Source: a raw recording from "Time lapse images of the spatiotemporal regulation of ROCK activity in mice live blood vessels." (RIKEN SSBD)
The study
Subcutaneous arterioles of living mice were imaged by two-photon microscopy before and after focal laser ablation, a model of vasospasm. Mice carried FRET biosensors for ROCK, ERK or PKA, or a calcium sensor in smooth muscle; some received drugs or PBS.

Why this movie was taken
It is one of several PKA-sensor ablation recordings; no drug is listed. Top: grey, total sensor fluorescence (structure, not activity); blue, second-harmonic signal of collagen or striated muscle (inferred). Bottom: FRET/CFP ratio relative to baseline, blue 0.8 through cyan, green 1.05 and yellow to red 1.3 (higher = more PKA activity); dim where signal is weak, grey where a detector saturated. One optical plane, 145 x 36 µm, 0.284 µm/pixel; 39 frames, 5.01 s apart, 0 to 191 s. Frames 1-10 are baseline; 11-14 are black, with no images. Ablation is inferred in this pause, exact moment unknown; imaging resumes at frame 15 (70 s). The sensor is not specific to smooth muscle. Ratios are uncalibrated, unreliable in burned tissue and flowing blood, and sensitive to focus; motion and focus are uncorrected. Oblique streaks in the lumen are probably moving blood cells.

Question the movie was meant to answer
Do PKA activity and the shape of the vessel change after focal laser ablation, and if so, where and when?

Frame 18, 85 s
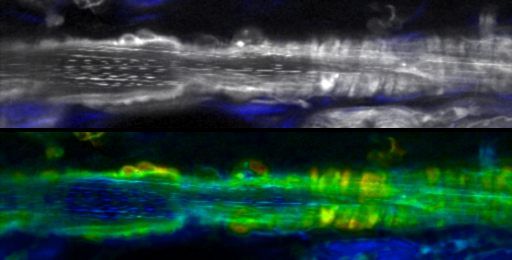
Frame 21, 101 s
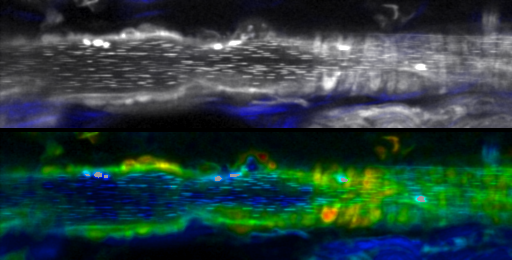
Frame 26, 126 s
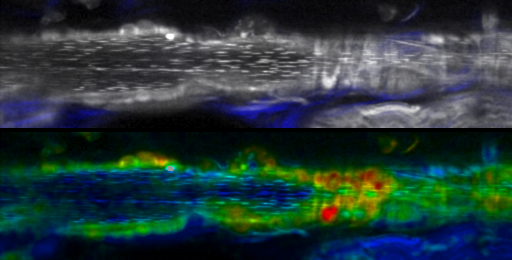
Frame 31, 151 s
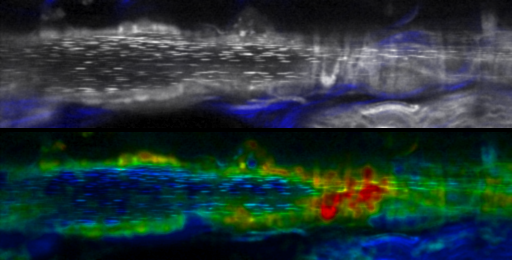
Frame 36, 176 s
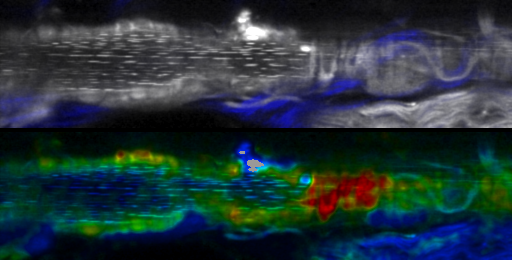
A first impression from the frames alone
Slow bodies and the leaning plug suggest that the PKA patch lies downstream of the wound. Seen: the isolated slanted traces of slow bodies lean the same way, down and toward the patch (beyond the hump at 111 s, between the humps at 116 s, the streak leaving the left clump at 141 s, a short trace at 166 s). From 171 s the plug is anchored in the outer hump, and its luminal part leans toward the patch, like a tail. Inference: if lines were scanned from top to bottom, these bodies moved from the left humps toward the patch, so flow ran from the plug to the patch. That would make the lopsided PKA response a downstream one, as expected if platelets or damaged wall release adenosine, prostacyclin or a prostaglandin into the blood. The notes left flow direction open. The slants could instead be true sideways paths of detaching bodies.

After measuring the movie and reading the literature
Slow cells lean rightward; downstream PKA claim unproven
Slow cells near a laser wound in one mouse arteriole leave slanted traces that probably mean blood ran from the wound toward a patch of raised PKA signal, but the signal was already creeping up before the wound and rose on both sides in the two sister recordings that could be compared, so delivery by blood is not supported.

A burned arteriole might raise PKA activity in its own downstream wall if a signal is released into blood. The first reader proposed this from the lean of slow bodies.

What could not be tested comes first. The record gives no scan order or line time, so flow direction rests on the convention that rows are scanned from the top. No mediator was measured and no unablated control was among the movies opened. The nearest available test, whether sister movies show a downstream-only rise, came out against the idea in 2 of 2.

All four named traces lean right, 1.5 to 4.1 pixels per row, but three sit where the wall steps the same way. Among all tall traces the lean is even, 57 to 51; among bright ones it is 16 to 6. At 80 s several bodies form chevrons turning at the same rows, leaning left above and right below. So the column probably reversed during one scan, and lean records motion. Flow from wound to patch is about 70% likely. The plug leans right by 10 pixels only in the last frame, under 2 at 176-181 s.

The patch gains 0.17 in ratio while the left lower wall and the far right stay flat. It is bounded and was rising before the large plug appeared, though small clumps were already present.

A check of the baseline changed my view. Before ablation the ratio already rises in 14 of 16 bins here and 48 of 48 in the sisters (visible), including the patch's own walls. Part of any later rise may be drift or an effect of imaging. Rates after ablation are higher in all four movies, but modestly, and early and late maps agree unreliably. Thus even the role of the wound is not secured.

In 004 and 007, the two sisters with a placed wound, both sides end higher. In 007 the left reaches +0.05 first, frame 20 against 23. In 004 the right rises more and sooner, which favours the first reader, but a second vessel there and dim tissue rise too. The lean itself is mixed in 007. In 008 sides cannot be assigned.

The best reading is an uneven wall response or drift, sampled face-on right of x 310 and through the lumen to the left. The flat left lower wall is not fully explained by it. The closest opened paper reviews PKA activation in platelets during thrombosis and names prostacyclin and NO; it does not compare sides in the passages read. The source paper was not found. Scan metadata, a line scan, unablated controls and repeated burns are needed.

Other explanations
Blood-borne downstream mediator (prostacyclin, adenosine, prostaglandin), about 12%. For: patch on the probable downstream side; in 004, which leans the same way, the right rises more (+0.18 v +0.09) and sooner (+0.05 at frame 18 v 22). Against: both sides rise in 2 of 2 testable sisters; in 007 the left crosses +0.05 first (frame 20 v 23), +0.03 together (19 v 19); patch bounded, with no rise at the right field edge (the vessel leaves the plane there); patch rising by 101-126 s, before the large plug at 171 s, though smaller clumps were present from 90 s; patch walls rising before ablation.
Drift or a scan-evoked rise independent of the wound, as a contributor, about 60%; as the whole cause of the patch, about 15%. For: 62 of 64 bins before ablation; dim off-vessel tissue drifts too (004 0.942 to 1.007; 007 0.990 to 1.069), and a second vessel in 004 rises 0.984 to 1.170. Against: main's upper tissue control does not rise (1.079 to 1.014).
Local spread through wall or tissue, or uneven burn damage, about 35%, not tested.
Plane or focus as main cause of lopsidedness, about 35%. For: plane is face-on to the wall right of x 310; patch grey halves, 157 to 78. Against: neighbouring x 395-500 dims 119 to 70 without a ratio rise.
Wall shape or sideways paths for the x 188-219 traces, about 30%. Reversed scan order or flipped image, about 20%. These rivals overlap and need not sum to 100%.

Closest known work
Nearest opened: PMC7383902, a review from the makers of PKA and ERK FRET mice. Same: PKA FRET imaging in thrombosis; it reports Hiratsuka et al. seeing PKA activated in platelets and names prostacyclin and NO as acting through PKA. Differs: platelets; the passages read give no upstream/downstream comparison of wall PKA. The original Hiratsuka paper was not found or read. Left as new: only the unproved lopsided wall patch of one movie.
PMC13738708 (opened, short text): bounded endothelial calcium wave around a laser injury; calcium, no flow comparison in that text.
PMC11496778 (abstract only): PGE2 from one cell activates PKA in reporter cells in culture; no vessel or flow.
PMC3788741 (abstract only): simulated flow around an arteriolar thrombus; no signalling.

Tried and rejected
Withdrawn from my first draft: '3 of 3 sisters rise on both sides' (008 has no placed wound, so 2 of 2), 'already known' (no opened paper reports this), and treating the sister rises as wound responses without checking the baseline.
Row-lag correlation of fast cells: periodic, can alias, no direction. Slope census: depends on brightness cut-off and includes structure. Seeded tracking of frame 17: shows reversal but jumps to fixed cells, so no speeds quoted. 007 frame 15 ridge noisy in rows 60-70; 004 frame 16 orientation -0.21, opposite to its other frames. 004 plug leans right in most frames but reverses in frame 20, probably because of a passing body. No partly filled scan to show scan order.
Image processing: one plane, no projection. Fast-scan and slow-scan timing create the slants. The same-row spacing could reflect line averaging (not recorded). Smoothing blurs slopes; 5-s sampling prevents following a body between frames; ratios are read back from colours clipped at 1.3 and from masked bright pixels, so sizes are approximate. The 008 off-vessel control was erratic and is not used.

